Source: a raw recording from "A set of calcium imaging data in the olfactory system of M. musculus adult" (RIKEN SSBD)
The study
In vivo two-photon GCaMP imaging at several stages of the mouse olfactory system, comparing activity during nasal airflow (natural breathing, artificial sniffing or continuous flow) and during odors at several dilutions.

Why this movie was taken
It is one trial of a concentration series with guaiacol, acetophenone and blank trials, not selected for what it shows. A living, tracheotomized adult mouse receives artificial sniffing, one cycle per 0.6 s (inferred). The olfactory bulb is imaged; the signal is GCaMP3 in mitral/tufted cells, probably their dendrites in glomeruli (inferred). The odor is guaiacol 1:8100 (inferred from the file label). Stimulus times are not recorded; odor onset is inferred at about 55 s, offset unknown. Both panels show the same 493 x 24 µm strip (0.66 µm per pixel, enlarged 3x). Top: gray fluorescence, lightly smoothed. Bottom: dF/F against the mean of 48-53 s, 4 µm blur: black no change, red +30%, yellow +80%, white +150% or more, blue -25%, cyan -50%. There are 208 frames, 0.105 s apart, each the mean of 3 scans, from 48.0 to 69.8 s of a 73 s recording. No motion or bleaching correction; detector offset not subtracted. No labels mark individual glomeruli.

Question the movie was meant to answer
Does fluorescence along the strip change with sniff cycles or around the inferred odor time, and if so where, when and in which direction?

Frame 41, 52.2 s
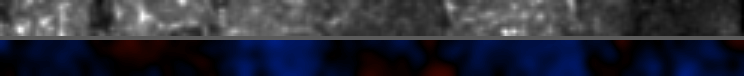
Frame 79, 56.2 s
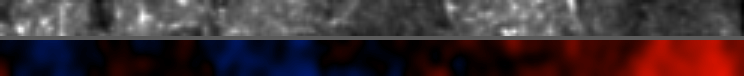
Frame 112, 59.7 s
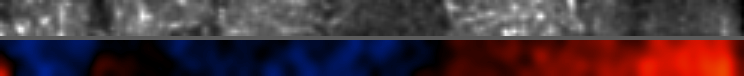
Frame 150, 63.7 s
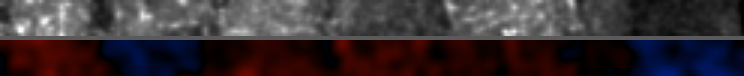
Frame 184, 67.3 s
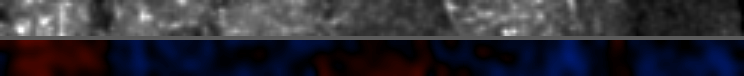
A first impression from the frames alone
The first domain's suppression does not track the far domain's activity, and both burst together: possible receptor-level antagonism with release. Seen, with values from the notes: the first domain's peaks shrink sniff by sniff from 56.5 to 59.6 s and it remains strongly negative at 60.4-61.1 s, while the far domain's peaks sag to about 24% at 60.3 s. At 61.4-61.5 s the far domain reaches its maximum, about 55%, just as the first domain leaps to nearly 30%. If far-domain output were inhibiting the first domain, the deepest suppression should accompany the strongest far activity, yet the strongest far burst coincides with the first domain's highest point. Established knowledge: odorants can antagonize or inversely agonize some olfactory receptors. Inference: guaiacol may slowly reduce airflow-driven or ambient-odor drive in the first domain's sensory neurons, with rebound on removal. Adaptation of the sensory neurons, or inhibition from glomeruli outside the strip, remains possible. The blank is not a neutral comparison, because the first domain rises there.

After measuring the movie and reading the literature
Guaiacol dims one glomerulus; flare's cause untested
In both guaiacol trials of one mouse, one patch of the smell-processing layer slowly dims and then flares for one sniff together with a distant excited patch, near the inferred end of the odor; other patches also lose part of their sniff rhythm, so the movies do not show that guaiacol blocks the first patch's receptor.

No movie here tests the cause: sensory terminals, inhibitory blockers, flow and valve times are all missing. What follows separates what is seen from what is inferred.

Seen. The first domain is a glomerulus-sized patch that brightens with each artificial sniff. In both guaiacol trials (2 of 2, one mouse) it declines over several seconds while a far domain is excited. Its mean falls by 0.10, outside the range of 24 overlapping odor-free windows in each trial. At 61.34 s both domains flare in one sniff, to 29% and 52% in the main movie. Of 12 sniffs, this one is the far maximum and the first domain's largest swing in each trial. Motion, saturation, repeated frames and a whole-field gain step do not explain it, nor would the blur or 3-scan averaging.

The claim that suppression does not track the far domain is not secure. Without the flare, sniff means correlate at -0.12 raw but -0.78 after detrending, and the second trial is inconsistent. One coincident flare cannot exclude inhibition, particularly if both domains received an external push.

Such a push is my preferred account of the flare. Acetophenone trials place odor offset at about 61.2-61.7 s. In the blank, the far domain flares at 61.65-61.86 s and the first domain flares at onset, without odor. Against this, the blank offset flare is later and spares the first domain, acetophenone trials show no clear far flare, and valve times are unknown. A release rebound remains possible.

The decline could reflect reduced sensory input. First-domain sniff amplitude falls to 0.78 and 0.72, and mean signal above the acetophenone silent level to 0.78 and 0.79. But the fourth domain loses similar amplitude in both trials and the third clearly in one; opening the blank line lowers amplitude in the fourth and fifth. A receptor-specific action is therefore not favored. A guaiacol-excited unit touches the first domain's lower left edge in both trials, a candidate source of inhibition, though it also rises in the blank. Acetophenone excites and then silences this domain, so adaptation or line contamination is possible too.

The nearest paper opened, PMC8059884, already reports suppressed mitral/tufted responses accompanied by reduced glutamate and lists adaptation and receptor inhibition among causes. PMC7335155 shows antagonism in mouse sensory neurons for mixtures. The likely source paper could not be read. What remains is one repeatable example of a known kind, with its mechanism open.

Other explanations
Probabilities refer to the slow decline and overlap, since causes can coexist.

1. Receptor antagonism or inverse agonism (the reader's reading): about 0.15. For: slow build-up, proportional loss. Against: amplitude loss in other domains; the flare coincides with maximal guaiacol-excited activity. That point is limited, because a concentration rise was not measured and GCaMP3 decay blurs clearance.

2. Lateral inhibition from the far domain: about 0.1. For: detrended correlation -0.78 in 1 of 2 trials. Against: not consistent in the other; about 420 µm away.

3. Inhibition from glomeruli outside the strip or a broad inhibitory network: about 0.3. For: a unit at the lower left edge, touching the first domain, is excited by guaiacol in 2 of 2 trials (+0.12, +0.22 at 56-58 s); several domains lose amplitude. Against: edge and first domain flare together; the edge unit also rises in the blank (+0.09), when the first domain is excited.

4. Adaptation after weak activation: about 0.15. For: small rise in the first guaiacol sniffs; acetophenone excites, then silences this domain.

5. Altered flow or residual acetophenone in the line: about 0.25. For: blank changes several domains; first-domain baseline is dim in the blank (0.25 against 0.37-0.41) while the second, third and fifth match. Against: the blank effect on the first domain has the opposite sign.

6. Motion, bleaching or display artefact: below 0.03.

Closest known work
Nearest, opened: PMC8059884. Same: odor-suppressed mitral/tufted responses that change over successive inhalations. It reports suppression nearly always accompanied by reduced glutamate and already offers OSN adaptation, receptor-level inhibition or lower external tufted drive as causes. Differs: glutamate imaging; no guaiacol or offset co-burst in the passages read. Left as new: only this guaiacol/glomerulus case and the shared flare, in one mouse.

PMC7335155 (opened): antagonism in mouse sensory axons and somata in vivo, but for odor mixtures; it cites Inagaki et al. 2020 on inhibition in OSNs, not opened.

PMC13116878 (opened): basal glomerular activity driven by airflow and slightly by ambient odor; does not report this suppression in the passages read.

PMC11908152 (opened): mitral/tufted glomeruli suppressed by odor, explained by a model with intra- and interglomerular inhibition; awake mice.

PMC8085013, PMC5915184 (abstracts only): receptor antagonism, including Olfr73 antagonism not replicated in vivo.

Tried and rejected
Motion and whole-field gain step: excluded. Sniff-by-sniff dissociation or coupling of first and far domains: depends on detrending and on which sniffs are kept, so neither is claimed. Equal scaling as evidence for a receptor site: my first draft leaned on it; the added test found amplitude loss in other domains too, so I withdrew that weight. 'Guaiacol had not cleared' as an argument against release: weakened, since acetophenone timing puts offset at about 61.2-61.7 s and far signal afterwards may be lingering odor or slow decay. Blank as neutral control: it is not. PMC7443284 was not in the collection; a valve-transient search was refused.

